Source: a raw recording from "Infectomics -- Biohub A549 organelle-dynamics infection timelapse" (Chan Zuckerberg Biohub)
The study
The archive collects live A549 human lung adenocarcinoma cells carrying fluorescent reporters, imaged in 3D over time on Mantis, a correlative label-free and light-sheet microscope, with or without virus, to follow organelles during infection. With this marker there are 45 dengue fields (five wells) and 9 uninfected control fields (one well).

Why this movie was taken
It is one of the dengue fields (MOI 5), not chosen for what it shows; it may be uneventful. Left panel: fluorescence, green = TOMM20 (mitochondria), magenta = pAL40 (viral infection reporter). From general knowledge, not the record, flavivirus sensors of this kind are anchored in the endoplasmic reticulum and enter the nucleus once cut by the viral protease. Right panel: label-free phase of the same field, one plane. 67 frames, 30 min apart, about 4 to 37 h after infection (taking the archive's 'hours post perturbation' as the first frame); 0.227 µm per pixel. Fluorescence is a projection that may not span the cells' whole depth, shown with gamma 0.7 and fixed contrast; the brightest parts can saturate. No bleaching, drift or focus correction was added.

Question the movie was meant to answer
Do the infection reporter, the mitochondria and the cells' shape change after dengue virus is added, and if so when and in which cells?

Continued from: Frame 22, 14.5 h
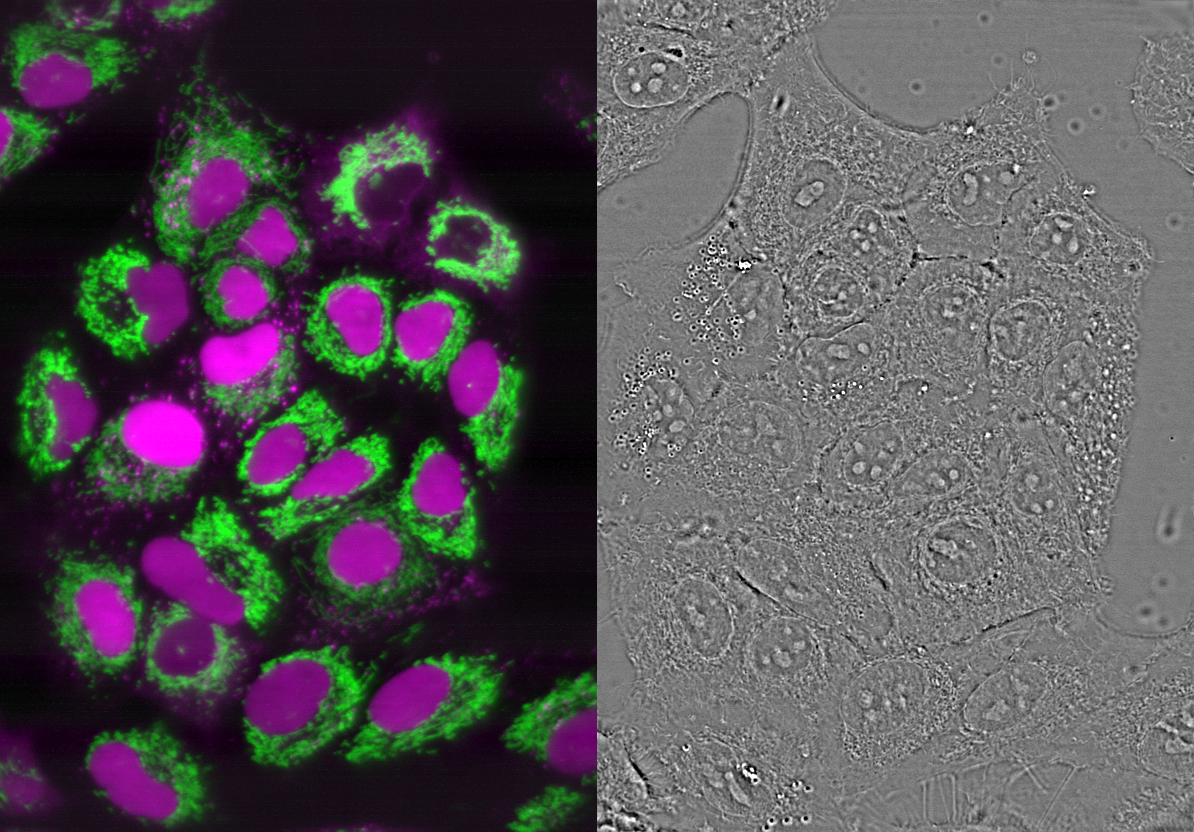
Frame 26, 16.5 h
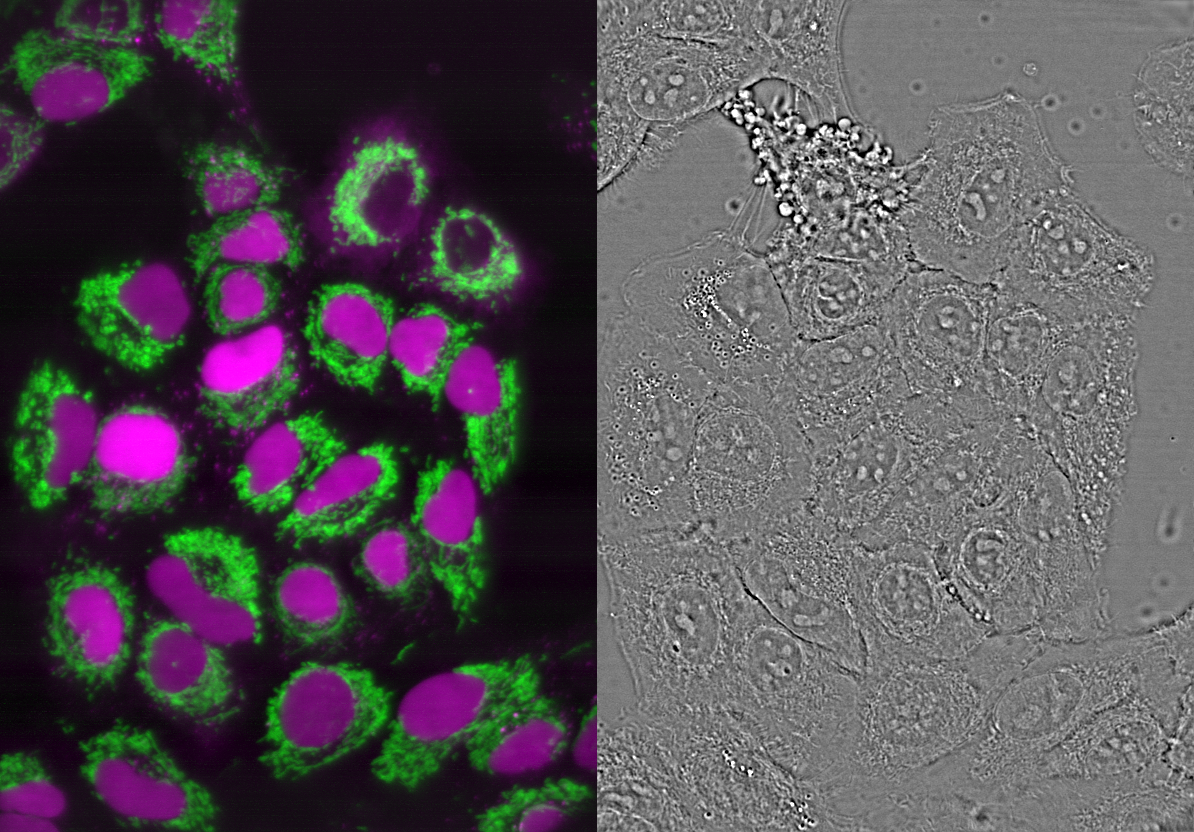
The upper-left cell collapses abruptly and probably begins to die by apoptosis. It is still spread at 16.0 h, but by 16.5 h it is shrunken and covered in blebs, with retraction fibres marking its former adhesions. Its TOMM20 signal crowds around a smaller nucleus in which pAL40 is dimmer and mottled. In other cells, caspase-activated ROCK drives such blebbing through actomyosin. Its pAL40 was only moderate, so dengue as the cause is unproven; the two brightest cells remain attached, with mitochondria beside their saturated nuclei.

The looser lower-right cell divides: it is round at 15.0 h, two cells at 15.5 h, and flattening at 16.0 h. Its pAL40 spreads through the cell as the nuclear envelope presumably opens, then refills both nuclei within an hour. This fits a soluble, re-imported reporter, so such post-mitotic rises need no new cleavage. A lower-right edge cell divides similarly.

The small lower cell's nucleus brightens without division; the upper daughters stay dim.

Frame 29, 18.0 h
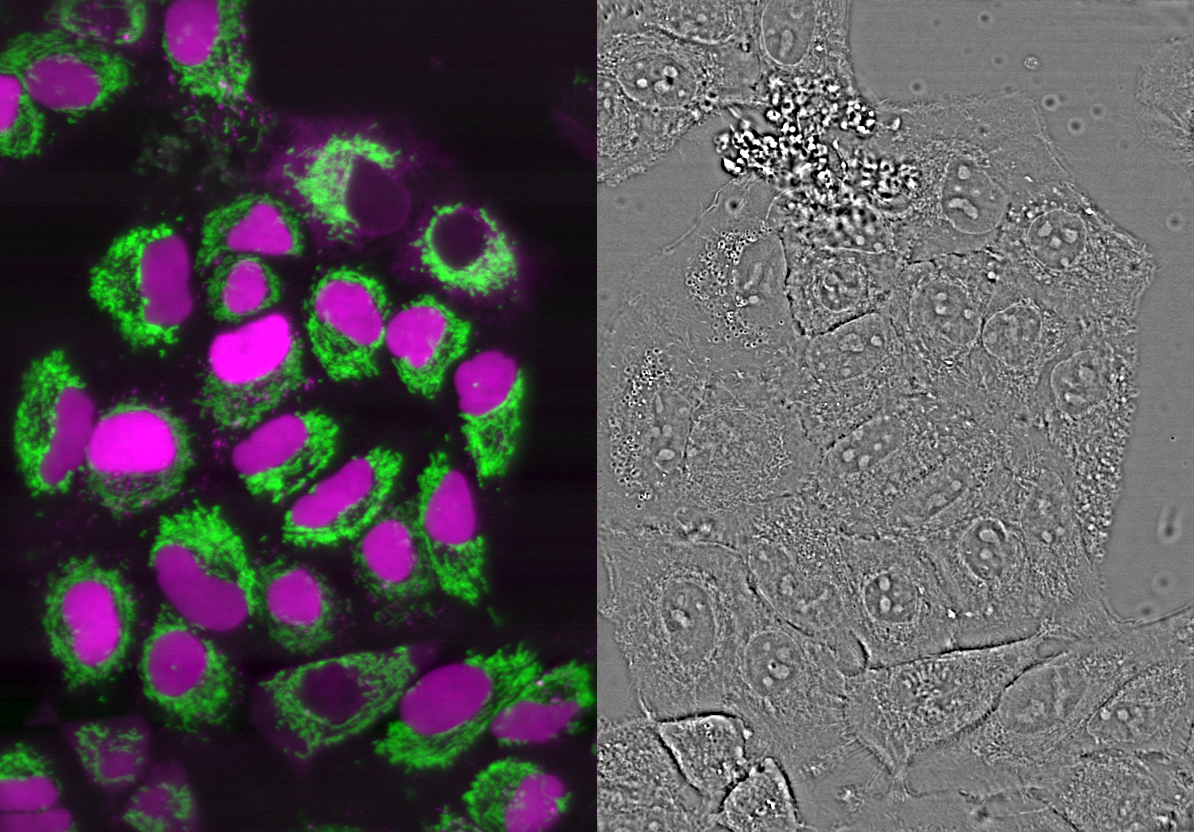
The upper-left cell finishes dying, which strengthens the apoptosis reading. By 17.0 h it is a compact heap of blebs with almost no TOMM20 or nuclear pAL40, and by 18.0 h its fragments have spread over its neighbours. The lost fluorescence probably reflects leakage or breakdown of the proteins, although lifting out of the imaged depth could contribute. Viral cause remains unproven: both saturated infection candidates stay attached, with threadlike mitochondria.

The granule-rich cell at the bottom left is round with a probable metaphase plate at 17.0 h and is two flattening daughters by 18.0 h. A bottom-right cell is in cytokinesis at 17.5 h, and pAL40 is refilling a daughter nucleus at 18.0 h. The large lower-central cell abruptly loses its nuclear pAL40 at 18.0 h, to nearly the cytoplasmic level, as its edges draw inward and its nuclear border blurs. This fits entry into mitosis, with envelope breakdown releasing the soluble reporter, rather than reversal of infection; a nuclear envelope failing before death would look the same. The upper daughters' nuclei remain dim, while a cytoplasmic pAL40 haze suggests much of their sensor is uncleaved.

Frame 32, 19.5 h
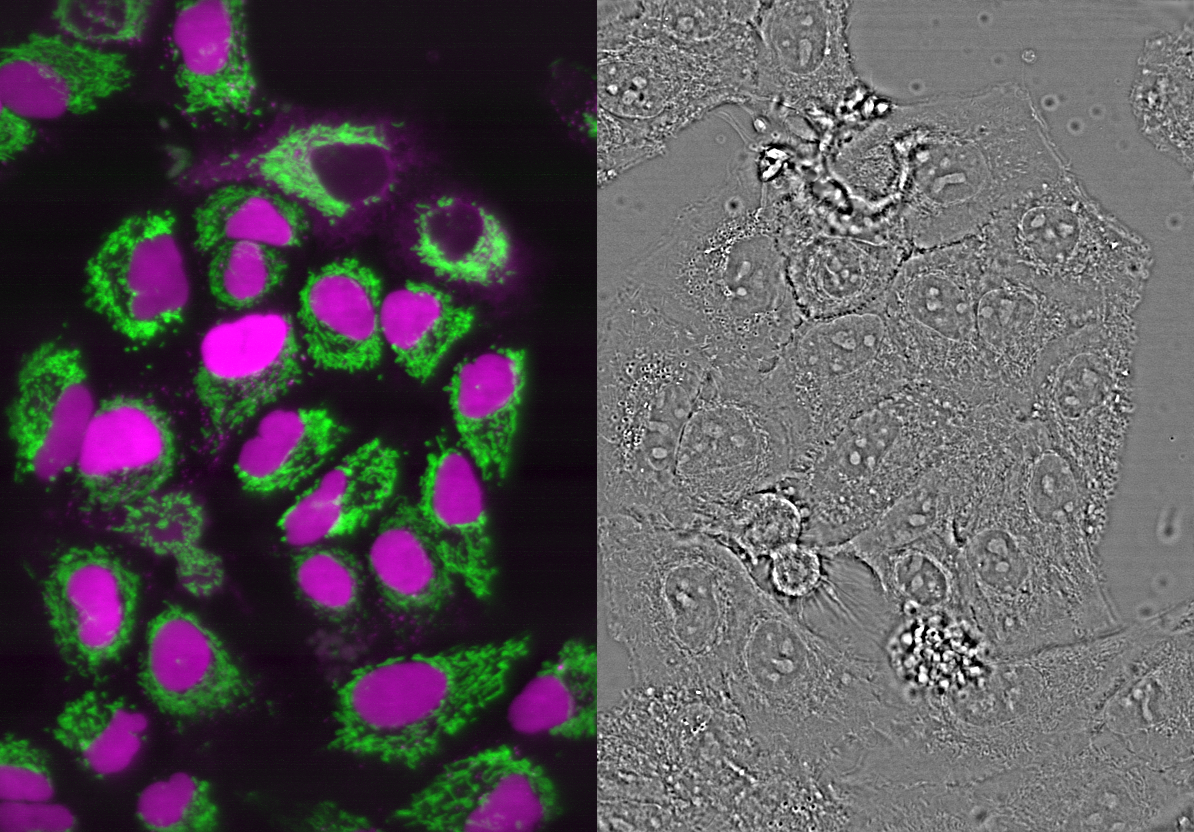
A second cell dies: the large lower-central cell, within an hour of losing its nuclear pAL40. By 18.5 h it is a round, blebbing cell, and by 19.0 h a heap of fragments with almost no TOMM20 or pAL40, as in the upper-left cell. It never separates into daughters, so it either died during mitosis, after its envelope opened, or its nucleus turned leaky early in apoptosis; TOMM20 was still threadlike when the pAL40 left. Viral cause is still unproven: its pAL40 was moderate, while both saturated candidates remain attached with threadlike mitochondria.

The bent-nucleus cell does divide. Its nucleus rounds as mitochondria shift aside at 18.5 h, pAL40 leaves the nucleus and mitochondria fragment by 19.0 h, and two lobes share a narrow neck at 19.5 h. The bottom-left daughters' nuclei refill with pAL40 by 18.5 h, again showing re-import.

The left upper daughter spreads mitochondria toward the dead cell's site; both upper nuclei stay dim.

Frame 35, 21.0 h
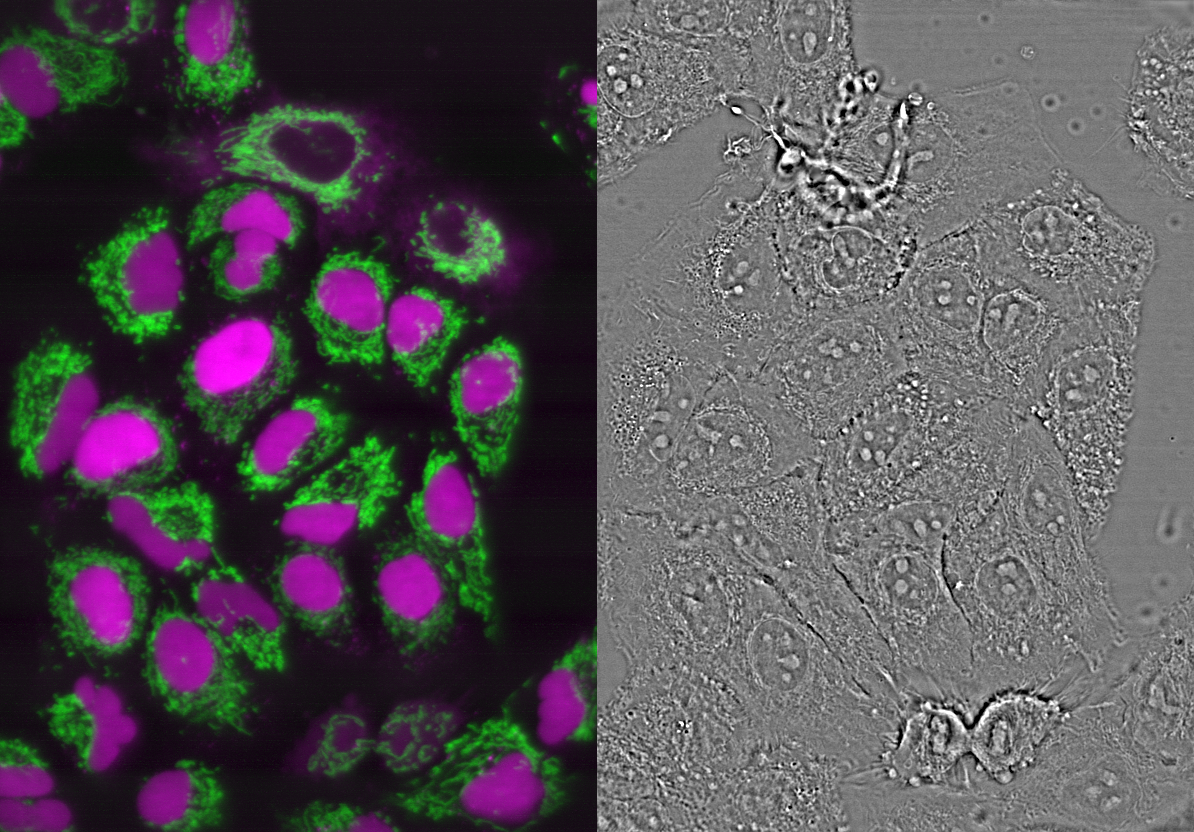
The large spindle-shaped cell at the island's lower edge divides, and it bears on the second death. Its nucleus holds pAL40 at 20.0 h; at 20.5 h the reporter is diffuse and faint through the cell while TOMM20 is still threadlike, and by 21.0 h two lobes share a narrow neck, so cytokinesis is under way. The dead lower-central cell passed through the same state at 18.0 h, its nuclear pAL40 dropping to nearly the cytoplasmic level between two frames with TOMM20 still threadlike, so death during mitosis is a good explanation for it; early leakage in apoptosis is not excluded.

That cell's debris shrinks abruptly to small remnants by 20.0 h, perhaps cleared by neighbours, washed off or moved out of the phase plane, and surrounding cells cover the site.

The bent-nucleus cell's daughters flatten and refill their nuclei with pAL40 by 20.0 h, remaining dimmer than most neighbours, while their mitochondria gather beside the nuclei and extend threads. Both bright infection candidates stay spread with threadlike networks. The upper pair still excludes pAL40 from its nuclei, although the left one's mitochondria now encircle the nucleus.

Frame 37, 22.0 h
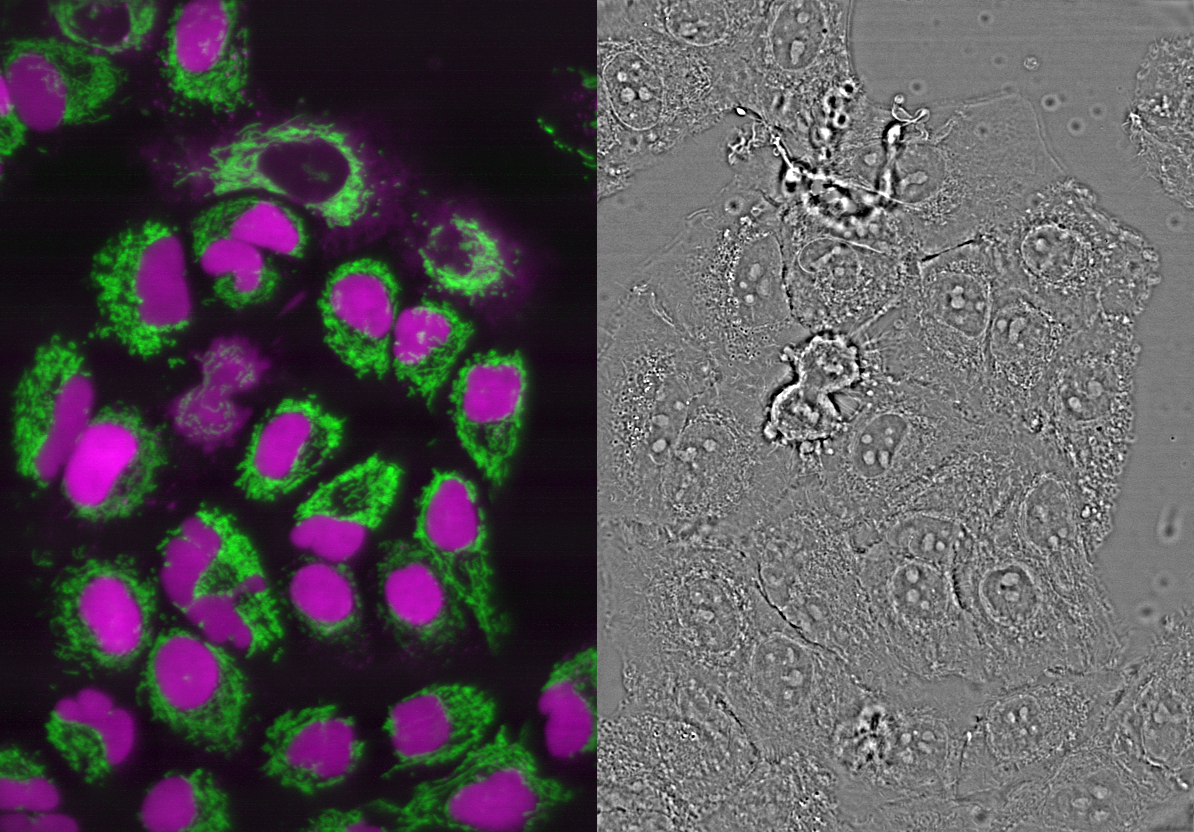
The upper of the two brightest infection candidates divides. Its near-saturated nuclear pAL40 becomes diffuse through a teardrop-shaped cell by 21.5 h, nucleus and cytoplasm almost equally bright, as TOMM20 breaks into short threads, and by 22.0 h two blebbing lobes share a neck. Nuclear envelope breakdown has released a largely soluble reporter, so the sudden dimming mostly reflects dilution into the cytoplasm, not less viral protease activity. Uninfected cells of this experiment keep pAL40 out of their nuclei, so leakage alone is a poor explanation for such a bright nucleus; infection of this cell, without a block to mitosis, is the likelier reading, although no independent viral stain confirms it. The lower candidate stays spread, very bright and threadlike in its mitochondria.

The spindle-shaped cell's daughters flatten and refill their nuclei with pAL40 by 21.5 h, showing that re-import can be visible within 30 minutes, and their mitochondria rebuild perinuclear networks. The bent-nucleus cell's daughters draw together until their nuclei and mitochondria abut, through migration, crowding or a cleavage furrow that has regressed. The two upper daughters' nuclei remain dim.

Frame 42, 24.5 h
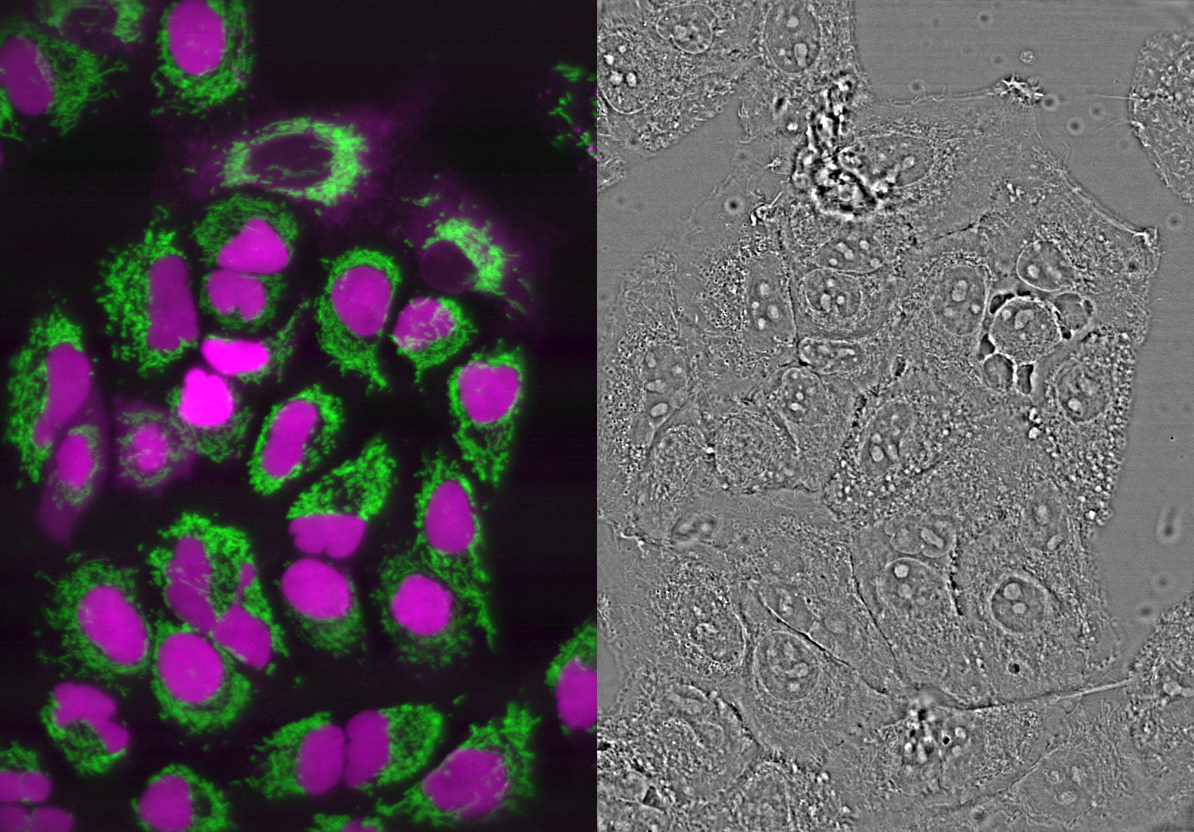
The lower infection candidate now divides too, so neither of the two cells with the strongest nuclear pAL40 has arrested. It is still spread at 23.5 h. By 24.0 h it is round, with pAL40 spread through the cell and mitochondria in short pieces, and by 24.5 h two flattening daughters are regaining nuclear pAL40, with a cytoplasmic haze remaining.

The upper candidate's daughters show where this leads. Their nuclei refill strongly by 22.5 h, supporting dilution rather than loss of the reporter, and then saturate as they flatten and regrow perinuclear mitochondria. Re-import into small nuclei explains the return; continued cleavage may add to it. Since uninfected cells divide without gaining nuclear pAL40, the two lineages suggest that dengue protease activity is compatible with mitosis here.

One right inner daughter becomes ringed by clear pockets that enlarge from 22.5 h, probably gaps opening at its junctions or large vacuoles. Its threadlike mitochondria and nuclear pAL40 persist, so death is not evident. The upper pair's nuclei stay dim, although the right one's mitochondria move to one side.

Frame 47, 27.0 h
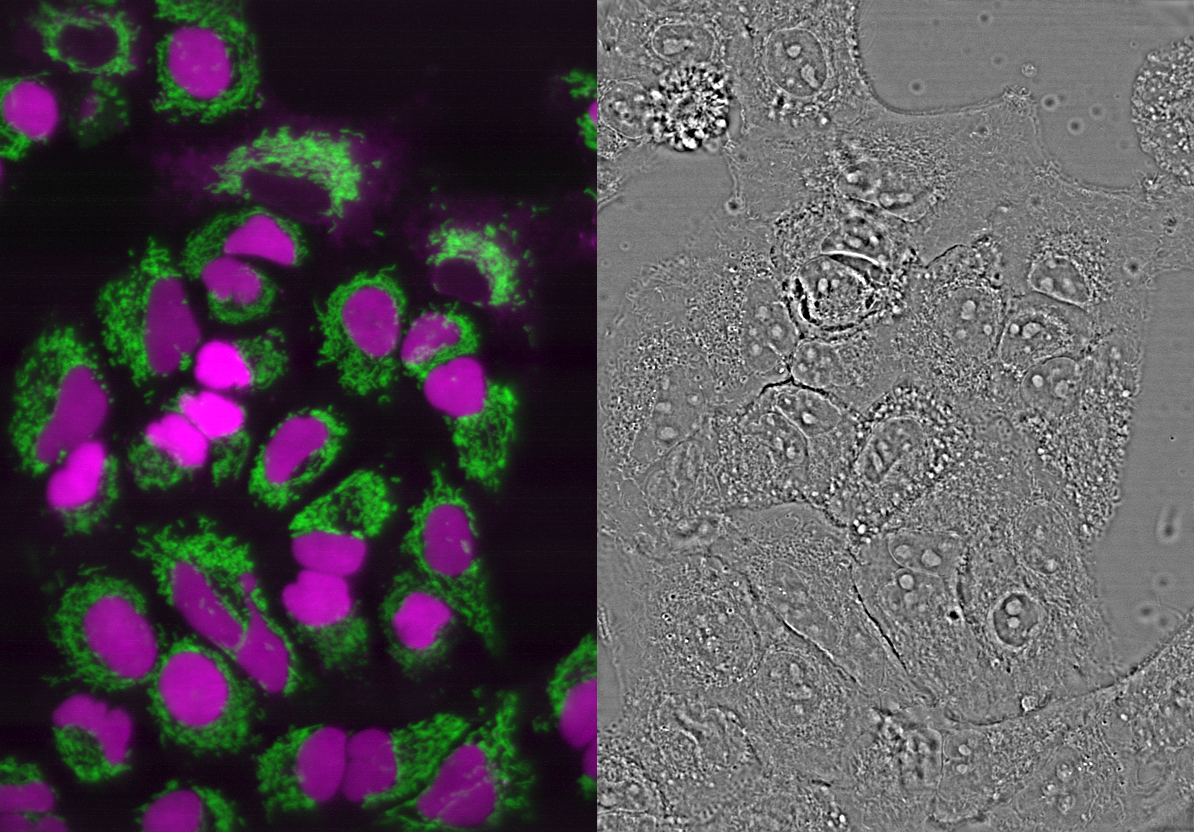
The lower infection candidate's daughters complete mitosis and reload their reporter. By 25.0 h pAL40 has left the cytoplasm and is concentrated in both nuclei, which reach the display limit as one sister moves up against the upper candidate's daughters. These four very bright cells descend from two parents, so the cluster reflects inheritance and migration rather than demonstrated viral spread. They remain attached, with fairly faint TOMM20 networks beside their nuclei.

The clear pockets around the right inner daughter shrink from 25.5 h and are nearly gone by 27.0 h. The cell survives, so they were reversible, probably junctional gaps or vacuoles. Similar crescents open around a small upper-central cell from 26.0 h.

At the upper-left corner, a cell becomes a blebbing heap by 26.0 h, and by 27.0 h the heap has little TOMM20 or pAL40, which suggests a third death. A compact pAL40-positive nucleus beside it could be a surviving sister or an incoming neighbour; the field edge hides which. The upper pair's nuclei stay dim.

